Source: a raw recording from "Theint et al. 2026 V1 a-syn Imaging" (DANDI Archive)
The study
Lewy body dementias involve alpha-synuclein aggregates in cortical neurons and impaired visual perception. The authors injected primary visual cortex (V1) of Thy1-jRGECO1a mice with alpha-synuclein pre-formed fibrils, which seed aggregates, or a control solution, and imaged the awake, head-fixed mice through a cranial window over the following months.

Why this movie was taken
It is one of many recordings made to compare spontaneous and visually evoked activity. It shows upper-layer V1 4 months after injection; which injection this mouse got is not stated. jRGECO1a brightens when neurons and their processes fire; it does not report aggregates. Left: fluorescence. Right: dF/F of the same field against each pixel's 30th percentile, 0 to +91%; faint flickering grain is photon noise. By protocol, gratings in one of 8 directions were shown to the opposite eye for 1 s, with 3 s of gray between; onsets and directions are not in the file. A 59.6 s excerpt, 150 frames, each averaging four 10 Hz raw frames (0.4 s apart), aligned in-plane and smoothed; depth motion and bleaching are uncorrected. Pixels are 1.1 µm.

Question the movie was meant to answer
Which neurons change fluorescence during grating presentation, when, how strongly, and are changes shared across the field?

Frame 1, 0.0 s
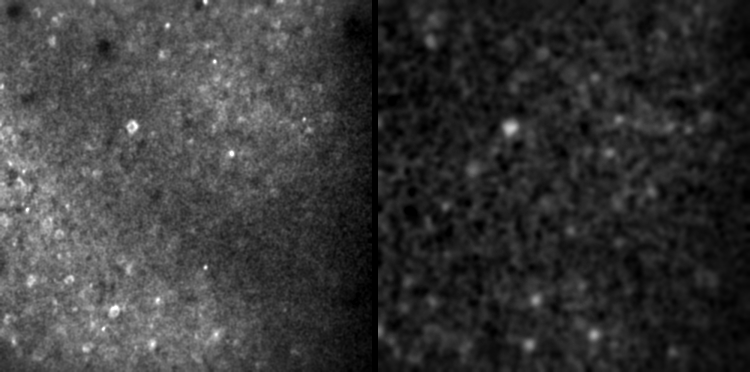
Upper-layer neurons of mouse visual cortex are caught here in a shared rise: neuropil calcium is about 12% above its resting level across the field, and a few cells are clearly active. Thy1 drives jRGECO1a mainly in excitatory pyramidal neurons. When these spike, voltage-gated channels admit calcium, which binds the sensor and brightens it. Clearance and unbinding then dim it, with a half-decay of about 0.11-0.18 s after visual responses in Thy1-jRGECO1a lines (PMC6181368), so a burst outlasts itself by only a few tenths of a second. Several somata appear as rings because the sensor carries a nuclear export signal. The haze between them is neuropil, the mesh of dendrites and axons that sums many inputs, and the round dark gaps are probably blood vessels.

In healthy V1, each pyramidal cell favours certain edge orientations or directions, so a grating should recruit a subset of cells, while arousal and running can shift the whole network. The experiment asks how such responses fare months after an injection that may have seeded alpha-synuclein aggregates, which this sensor cannot show.

At this moment one ring-shaped soma is the most active, about 70% above its own baseline, and three or so sources in the lower field are moderately raised. Some bright spots in the fluorescence show little dF/F, so their brightness is probably sensor load rather than firing. One frame cannot separate an evoked response from spontaneous firing.

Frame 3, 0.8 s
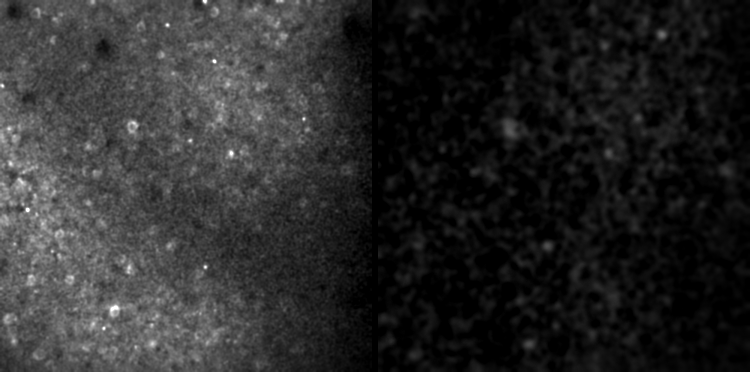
The active neuron is returning toward rest, and the network around it is settling too. The ring-shaped soma loses more than half of its dF/F within the first 0.4 s, then stays modestly above baseline. Probably its burst had already ended and calcium was being pumped out of the cytoplasm and into stores, while weak continued spiking could hold up the tail. One small source in the lower field stays weakly raised, while a brighter neighbour fades.

The neuropil drops in the same 0.4 s to about a third of its opening level. That shared fall could be the end of a broad synaptic input, evoked or arousal-linked. A small shift in depth could also contribute, since some faint somata and puncta come and go in the fluorescence without matching dF/F. No group of neurons switches on together, so nothing yet looks like a grating response.

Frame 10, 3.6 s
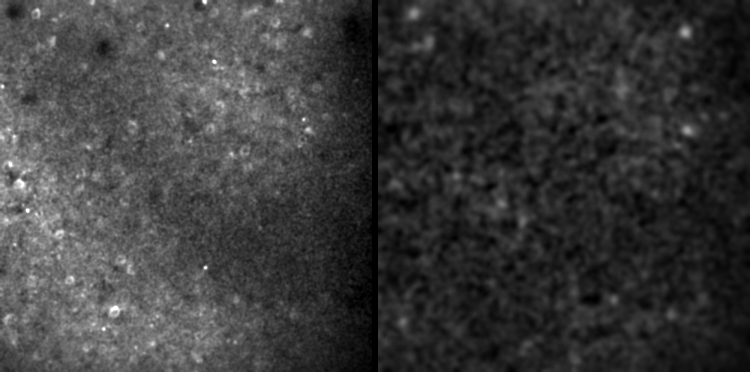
One neuron, to the side of the earlier ring-shaped soma, fires the strongest burst so far, and activity then spreads into a strong, field-wide rise. Its soma lifts slightly at 1.2 s and reaches the display ceiling (+91%) at 1.6 s, so its true peak is unknown, alongside three or so weaker cells scattered across the field. It is still bright at 2.0 s, decays towards baseline by 2.8 s, when the field is quietest, and rises again, less strongly, at 3.2 s. That sparse, scattered set could be a tuned subset or spontaneous firing.

The neuropil climbs from 2.8 to 3.6 s almost everywhere, from below baseline to about +13%, suggesting shared input, perhaps grating-driven or from arousal. Yet only a handful of somata stand out, and they are different cells near the field's upper corners and far side. The shared rise fits a subthreshold or distributed drive better than a local burst. However, the central soma nearly vanishes within 0.4 s and other rings fade as new ones appear, so depth motion may contribute.

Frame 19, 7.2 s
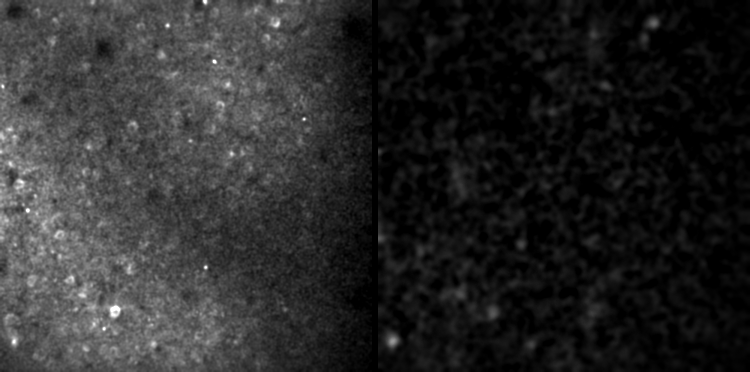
The neurons fire in a rotating, sparse sequence, while the neuropil makes a second shared rise and fall. The first rise halves by 4.0 s, leaving one soma in an upper corner active. At 4.8 s a neuron left of the field's centre gives the strongest transient of the interval, with several weaker cells in the upper half. It has faded by 5.6 s, when other cells are up: a group near the upper edge, two adjoining somata in the lower left and one in the lower corner. That turnover suggests brief, separate bursts rather than one sustained ensemble.

The neuropil builds gradually from 4.4 to 6.8 s, then falls by about two thirds by 7.2 s. As it falls, a second lower-corner soma, just below the one active at 5.6 s, switches on, so somatic firing is partly independent of the shared drive. The two shared peaks are about 3 s apart, so both cannot mark the same point of successive 4 s grating cycles; at least one probably reflects another input. The final fall is within the sensor's own decay, so it needs no depth motion, although some could be present.

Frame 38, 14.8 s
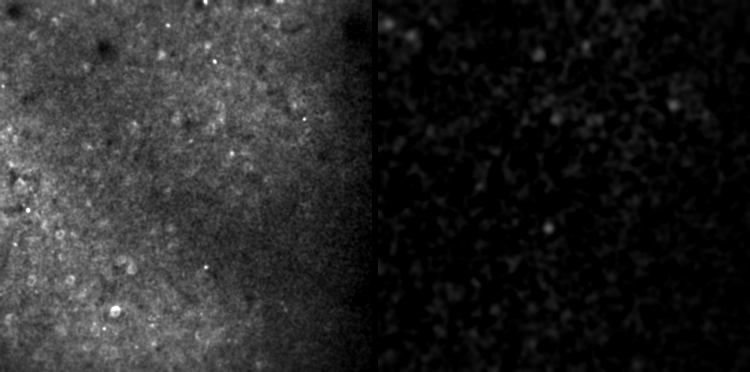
The V1 network returns to rest and then receives a train of short shared inputs. Neuropil calcium sinks to baseline by 8.4 s, is raised by about 8% from 10.8 to 11.6 s, and is back at baseline at 12.0 s. It pulses again at 12.4 s, drops at 12.8 s, and is raised more modestly from 13.2 to 14.0 s before fading by 14.8 s. Because each pulse lasts about a second or less and returns to baseline, brief grating responses could account for some of them. Arousal or running could still set how often they come, and the pulses are more frequent than one per 4 s cycle. The one at 11.6 s does end 8 s, or two cycles, after the rise at 3.6 s.

Individual neurons fire on their own schedules. Several lower-left somata are up at 9.2-9.6 s, before the shared rise. One of them is near baseline from 11.6 to 12.8 s, then active again at 13.2-13.6 s beside a different neighbour. That 4 s gap matches the grating cycle, but one repeat may be chance. By 14.8 s only scattered somata remain, mostly in the upper field. Several resting rings also change then, so a depth shift may exaggerate this turnover.

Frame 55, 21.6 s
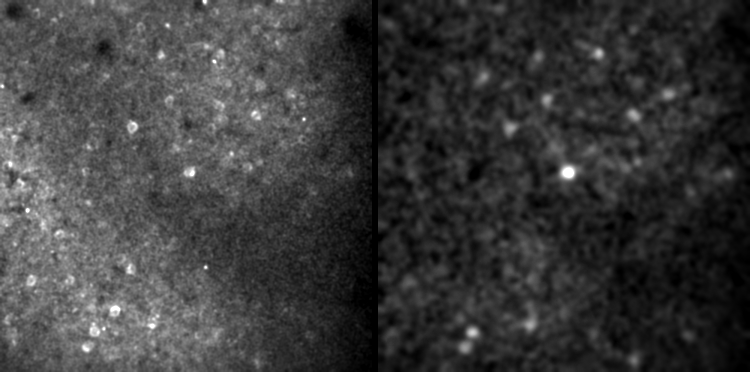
The V1 network alternates between lulls and shared surges, ending in the strongest shared activation so far. A first shared pulse comes at 15.6 s, 4 s after the one at 11.6 s, with few somata. By 16.4-16.8 s the neuropil is well below baseline, and at 18.4 s, in another dip, one neuron near the left edge bursts alone. At 19.2 s the neuropil is raised almost everywhere, with a few lower-left somata. It then sinks steadily to 20.8 s, when no neuron in the field stands out, and surges by 21.6 s, with one soma near the centre at the display ceiling and about ten others.

One lower-left neuron is active in both surges but silent between them, so some cells do join the shared drive. The pulses at 11.6, 15.6 and 19.2 s follow one another at nearly the grating interval, which makes a visual contribution plausible. The 21.6 s surge comes only 2.4 s after the last, so it cannot mark the same point of the next cycle. It could follow a different phase of the stimulus, such as grating offset, or be arousal-linked or spontaneous. Depth motion may add to the swings, but several rings that brighten were already visible at rest, which favours calcium entry in those cells.

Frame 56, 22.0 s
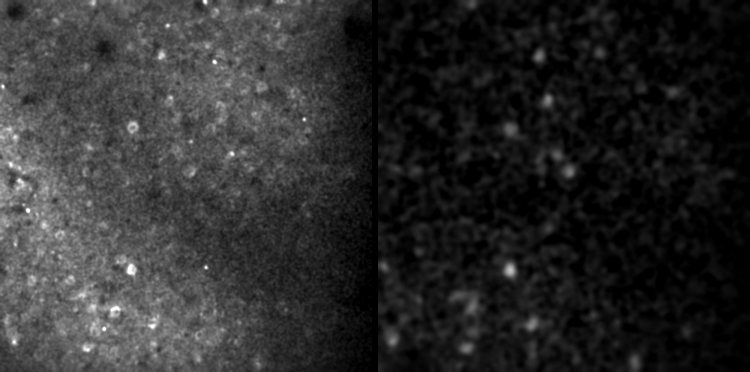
The surge collapses within 0.4 s, leaving a smaller, reshuffled set of active neurons. The neuropil loses about two thirds of its rise almost everywhere, so the shared drive has probably ended. The very bright central soma loses more than half its dF/F but stays clearly raised, as expected if its burst has stopped and calcium is being cleared. Two or three upper-field somata fade alongside it, while two others on the upper left hold on.

The fall is not uniform: one lower-left soma that was only weakly raised during the surge doubles to become the strongest in the field, and another near the lower-left corner brightens. These late cells probably fire on separate input rather than with the surge. One peak seen for so short a time could suit a brief grating response, but arousal or spontaneous input fits too. A fall of this size is within the sensor's decay, so depth motion is not needed to explain it, though a small shift may add to it.

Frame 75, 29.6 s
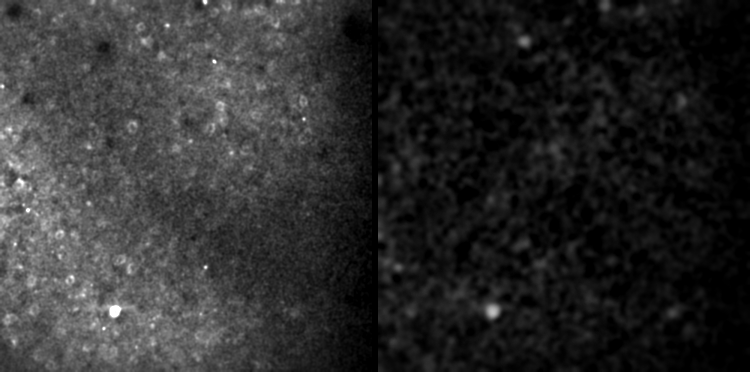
The V1 network rebounds after the surge, gives one more sharp shared pulse, then falls into a deep lull while single neurons keep bursting. Neuropil calcium is raised by 8-10% across the field from 22.8 to 23.6 s. One central neuron bursts at 24.4 s and another near the upper edge reaches the display ceiling at 25.6 s; thin active streaks at these times are probably dendrites or axons. The lower-left neuron that led at 22.0 s is active again at 25.2-26.8 s after falling to baseline.

At 27.6 s the neuropil jumps to about +10% and recruits an upper-right pair of somata and a lower-left corner soma, two of them strongly. The neuropil falls by 28.0 s while these cells stay bright. This pulse comes 4 s after the end of the rise at 23.6 s, and those at 3.6, 11.6 and 15.6 s are whole multiples of 4 s earlier. That points to a grating-locked input.

By 28.4-28.8 s nearly the whole field is below baseline, so shared input has probably lapsed, though so uniform a dip could include depth motion. One lower-left neuron flickers up at 28.4 s, rests, and bursts at 29.6 s as the neuropil partly recovers. Its ring was visible throughout, favouring real calcium entry from its own firing.

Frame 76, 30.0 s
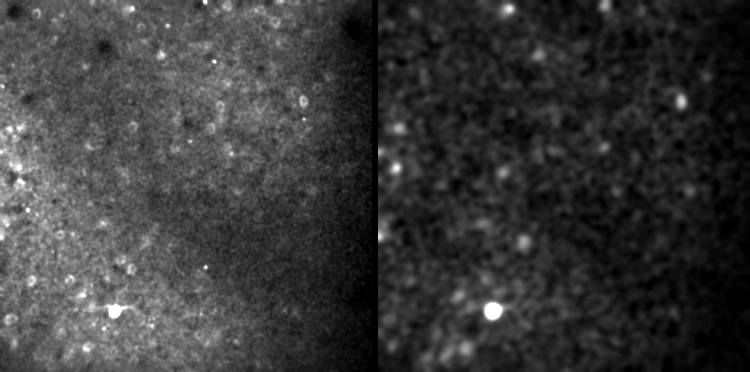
The V1 network switches from one neuron firing almost alone to a scattered set of roughly ten active cells within 0.4 s. The lower-left neuron strengthens until its dF/F reaches the display ceiling (+91%), so its true peak is unknown. Thin processes now stand out on both sides of its soma, probably proximal dendrites filling with calcium as spikes spread back into them; a faint one was already visible at 29.6 s. The soma looks filled rather than ring-shaped, probably because the display saturates and hides its dark nucleus.

Cells at the left edge, upper edge and upper right join together, while an upper-left soma active at 29.6 s fades. The neuropil more than doubles, to about +12%, so this activation nearly matches the 21.6 s surge in both shared signal and number of cells. Such abrupt, distributed recruitment could be a grating-driven response, but it comes 2.4 s after the pulse at 27.6 s, so the two cannot mark the same point of the 4 s cycle. Stimulus offset, arousal or spontaneous input are possible. Several rings dim, so depth motion may contribute, yet the upper-right ring was already visible before it brightened, favouring calcium entry there.

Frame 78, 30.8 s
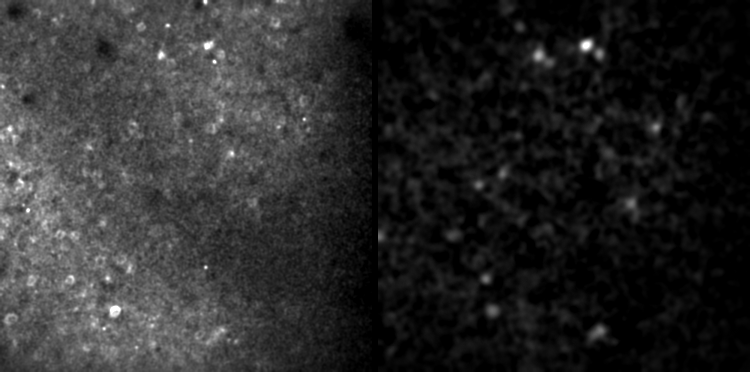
The lower-left neuron's burst ends and its calcium clears, while firing passes to other cells as the shared input fades. Its soma is still at or near the display ceiling at 30.4 s, then drops to about 35% dF/F by 30.8 s, a fall that fits calcium extrusion and sensor unbinding once spiking stops. Its processes have faded by 30.4 s. By 30.8 s the soma is again a ring with a dark centre, which supports display saturation as the reason it looked filled.

The left-edge, upper-edge and upper-right cells also fade. Two groups of somata in the upper field rise at 30.4 s, and one cell climbs to the display ceiling by 30.8 s, after the others have fallen. This staggered handover weakens the idea of a single grating-tuned subset and probably reflects separate inputs. The neuropil is still strongly raised at 30.4 s, then falls to about a third of that level by 30.8 s. A few late sources, including one in the lower field, were not visible at rest, so depth motion may contribute.

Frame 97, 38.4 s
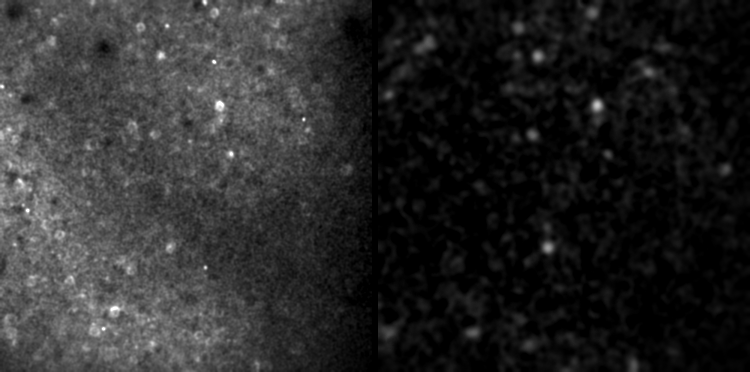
The V1 network falls into a lull, broken by weak shared rises, and then a few neurons restart it. A small pulse at 31.6 s fades, and at 32.0 s one upper-left soma fires almost alone. Neuropil calcium then sinks to its deepest point, about 12% below baseline at 32.8 s, when no neuron stands out and the upper-left soma has gone quiet. The neuropil recovers modestly at 33.2-33.6 s with a few other cells, falls below baseline by 34.4 s, rises weakly at 35.6 s without recruiting somata, and drops again at 36.0 s. The pulses at 27.6, 31.6 and 35.6 s are 4 s apart, so the grating-like rhythm may continue, weakly, through the lull. Depth motion may deepen these dips, but the upper-left ring stays visible while its dF/F falls, so its firing had probably stopped.

Somatic firing returns before shared drive. At 36.8 s about a dozen somata, among them an upper-field neuron, are active over silent neuropil. That neuron stays raised and is the strongest by 38.4 s, when about ten scattered somata and weak neuropil are active. One upper-left cell active at 30.8 s is active again, too little to establish tuning.

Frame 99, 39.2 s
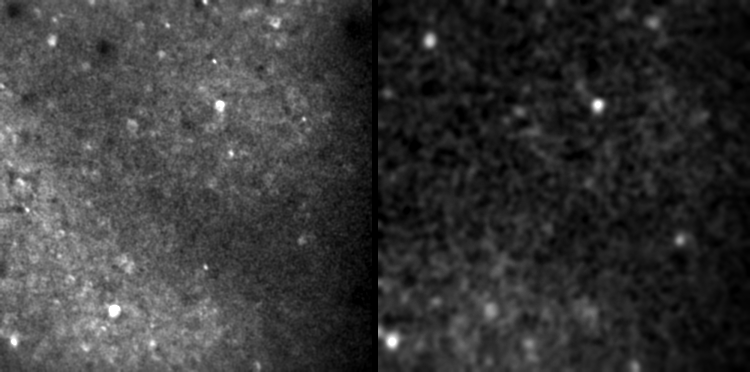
The shared input to V1 returns within 0.4 s, after the scattered somatic firing that preceded it had thinned out. At 38.8 s most cells active at 38.4 s are fading, including one below the field's centre, and the neuropil is still quiet. The leading upper-field neuron climbs to the display ceiling and stays there. Raised since 36.8 s, it is probably spiking repeatedly, and its activity began before this shared rise.

By 39.2 s neuropil calcium is up to about +10% across most of the field, most in the lower left, with new strong somata at the upper left and lower-left corner, the latter at the display ceiling. Two lower-left cells active at 38.8 s have faded. The onset comes about 4 s after the weak rise at 35.6 s, which favours a grating contribution, though arousal would fit too.

Depth motion probably contributes: several resting rings vanish, even small inert puncta smear and dim, a right-side cell appears where none was visible, and one lower-left ring now looks filled with only modest dF/F. The upper-left soma was already visible, favouring calcium entry there.

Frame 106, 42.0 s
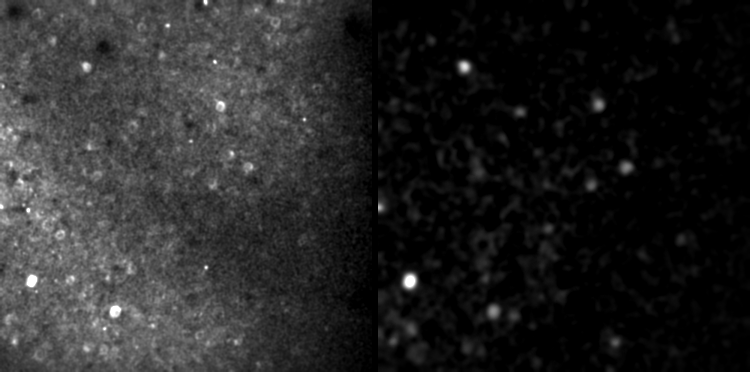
The V1 network adds strong, sparse firing to a shared rise that lasts about 2.5 s. Neuropil calcium stays near its peak at 39.6 s, eases by about 40% at 40.0 s and remains moderately raised until 41.6 s. So long a rise outlasts a 1 s grating and could merge an evoked response with sustained drive such as arousal. The leading upper-field neuron falls to about a third of its peak by 40.0 s, then fires again, while the upper-left and lower-left corner somata stay active.

By 40.8 s about fifteen scattered somata have risen. Two lower-left neurons hit the display ceiling; both were visible rings at 40.0 s, favouring calcium entry from their own bursts. One is the neuron that looked filled at 39.2 s, and short processes show beside it, probably proximal dendrites. A cell below the field's centre is gone by 41.2 s. Inert puncta are dimmer at 40.0 s and smeared at 40.4 s, so tissue motion contributes to some of these changes.

The bursts end at different times: one lower-left neuron has lost half its signal by 42.0 s, while the other remains at the ceiling and probably spiked longer. A second upper-left soma strengthens through 41.6 s. The neuropil drops to baseline only at 42.0 s, with several somata still active, which separates somatic firing from shared drive.

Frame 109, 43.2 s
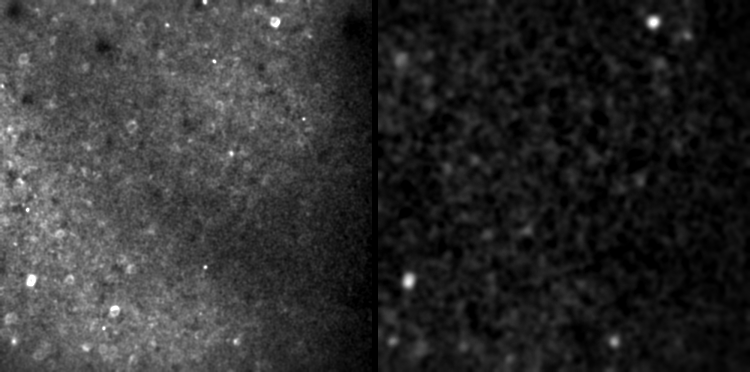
Firing in the V1 network passes from the fading upper-left and central cells to one upper-right neuron, while a lower-left neuron bursts again. The upper-left soma loses nearly all its dF/F by 42.4 s and the central ones are almost gone by 43.2 s. Some of their rings also fade or disappear, so depth motion may speed the apparent decay.

The upper-right neuron rises at 42.4 s, reaches the display ceiling at 42.8 s and is declining but still strong at 43.2 s. Its ring was already faintly visible at 42.0 s, favouring calcium entry from a brief burst. The lower-left neuron that had stayed strong drops by 42.4 s, is weak at 42.8 s and recovers by 43.2 s, probably from renewed spiking. The other lower-left neuron remains a bright ring with almost no dF/F, so its brightness now mostly reflects sensor load.

Neuropil calcium is weakly and evenly raised by 43.2 s, after the upper-right burst began. That order fits separate inputs better than one shared drive, though a grating response in single cells remains possible.

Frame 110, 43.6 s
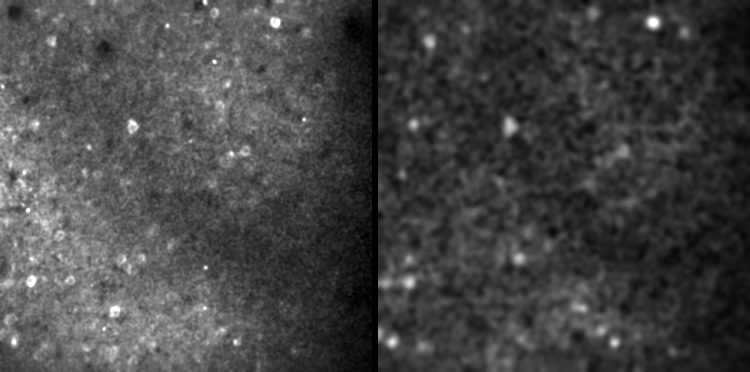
Shared input to V1 surges within 0.4 s to its strongest level so far and brings in a dozen or more scattered somata. Neuropil calcium, only modestly raised at 43.2 s, triples to nearly +20% across the whole field. New active cells include two or three in the upper left, a pair of sources in the lower field and a brighter soma in the lower-left corner.

The upper-right neuron stays at the display ceiling, probably because it is still spiking or clearing a large load, while the lower-left burster declines slightly, so single cells still keep their own timing.

Shared rises have now come at 27.6, 31.6, 35.6, 39.2-39.6 and 43.6 s, 4 s apart and spanning even the lull near 36 s. That regularity matches the grating cycle and makes stimulus-locked input the best explanation for this component, although the rises vary several-fold in strength, probably with direction and arousal. The upper-right pair, corner soma and lower-field pair join here, and the upper-right pair and corner soma were also the main recruits at 27.6 s.

The strongest upper-left recruit was already a faint ring, favouring calcium entry. Elsewhere one resting ring disappears and another appears with weak dF/F, so depth motion may contribute.

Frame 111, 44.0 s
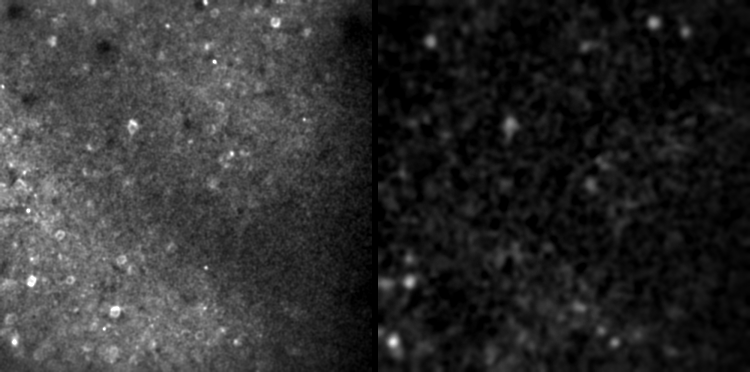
The shared input to V1 lapses within 0.4 s, while several of the neurons it overlapped with stay active. Neuropil calcium falls to about a third of its peak almost everywhere, back to its level just before the surge, so the surge itself lasted less than about a second. That brevity would suit a grating response. The fall is within jRGECO1a's decay, since visual responses in Thy1-jRGECO1a lines halve in about 0.11-0.18 s (PMC6181368), so it needs no depth motion.

A small depth shift may still act locally: a lower-field soma and an upper-left one lose both their dF/F and their resting outlines, and faint rings appear in the lower field without matching dF/F. Their loss is therefore weak evidence that firing stopped.

The upper-right neuron drops to a moderate level with its ring still visible, which fits calcium clearance after its burst. Its weaker neighbour and an upper-left soma remain active, and the lower-left corner soma keeps its full signal as the neuropil falls. Its continued activity probably reflects its own spiking, again partly separate from the shared drive.

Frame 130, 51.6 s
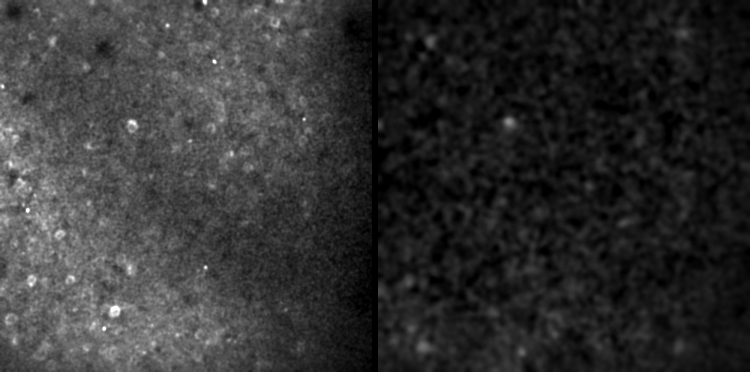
The V1 network drops into a deep lull, then restarts through a few neurons before shared input returns on a 4 s beat. Neuropil calcium is about 10% below baseline at 44.8 s and stays low to 46.8 s; depth motion may add to this, but several resting rings stay visible as their dF/F falls, so their firing had probably stopped. A few lower-left somata are active at 46.4 s over silent neuropil.

At 47.6 s the neuropil rises to about +11% across the field, 4 s after the 43.6 s surge, and the upper-right pair, the lower-left corner soma and the lower-field pair are active again, more weakly. The same group returning at the same interval favours a stimulus-locked ensemble over chance. The rise is over by 48.0 s, and by 48.8 s the field is well below baseline.

One lower-left neuron, active at 44.0 s and again from 47.6 s, then bursts over quiet neuropil. It sits at the display ceiling from 49.2 to 50.0 s, fades by 50.4 s and stays weakly raised. Its ring was visible beforehand, favouring a burst of its own. A neighbour and faint streaks, perhaps neurites, rise at 50.4 s. The next shared rise comes at 51.6 s, again 4 s on, but with only one upper-left soma standing out, as expected if different grating directions recruit different cells.

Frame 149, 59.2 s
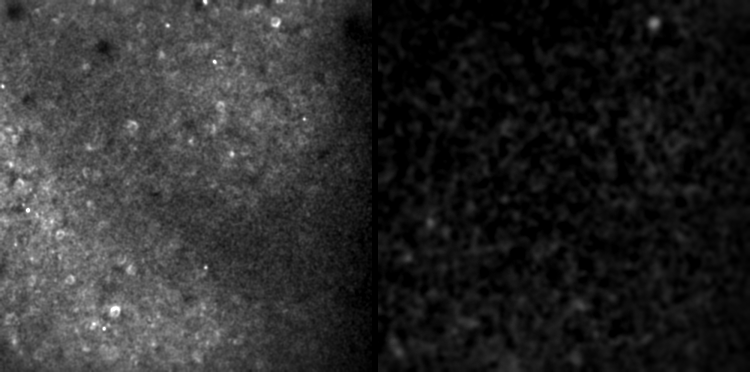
The V1 network swings between near-silence and shared activation, while neurons still burst at both phases. At 52.4 s one lower-left neuron reaches the display ceiling with the corner soma and a central cell, and at 52.8 s it is still strong over silent neuropil. It is at baseline by 53.6-54.0 s, when nearly all calcium signals are at or below baseline, and is active again at 54.8-55.2 s as shared input returns. Its ring remains visible during the lull, favouring a real pause in firing, though depth motion may deepen the field-wide dip.

The shared rise peaks at 55.6 s, 4 s after the one at 51.6 s, with an upper-right soma and a few others. By 57.2 s the neuropil is about 10% below baseline. At 58.0 s it is raised again, with about ten scattered somata. Two lower-left neurons reach the display ceiling, including a persistently bright ring, so high sensor load does not prevent its response. Both are near baseline at 59.2 s, when mainly one upper-right soma stands out and the neuropil has eased.

The rises at 43.6, 47.6, 51.6 and 55.6 s keep the grating interval, which makes a stimulus-locked component likely. The 58.0 s activation falls off that beat, so it probably reflects another phase of the stimulus, such as offset, or arousal or spontaneous input.

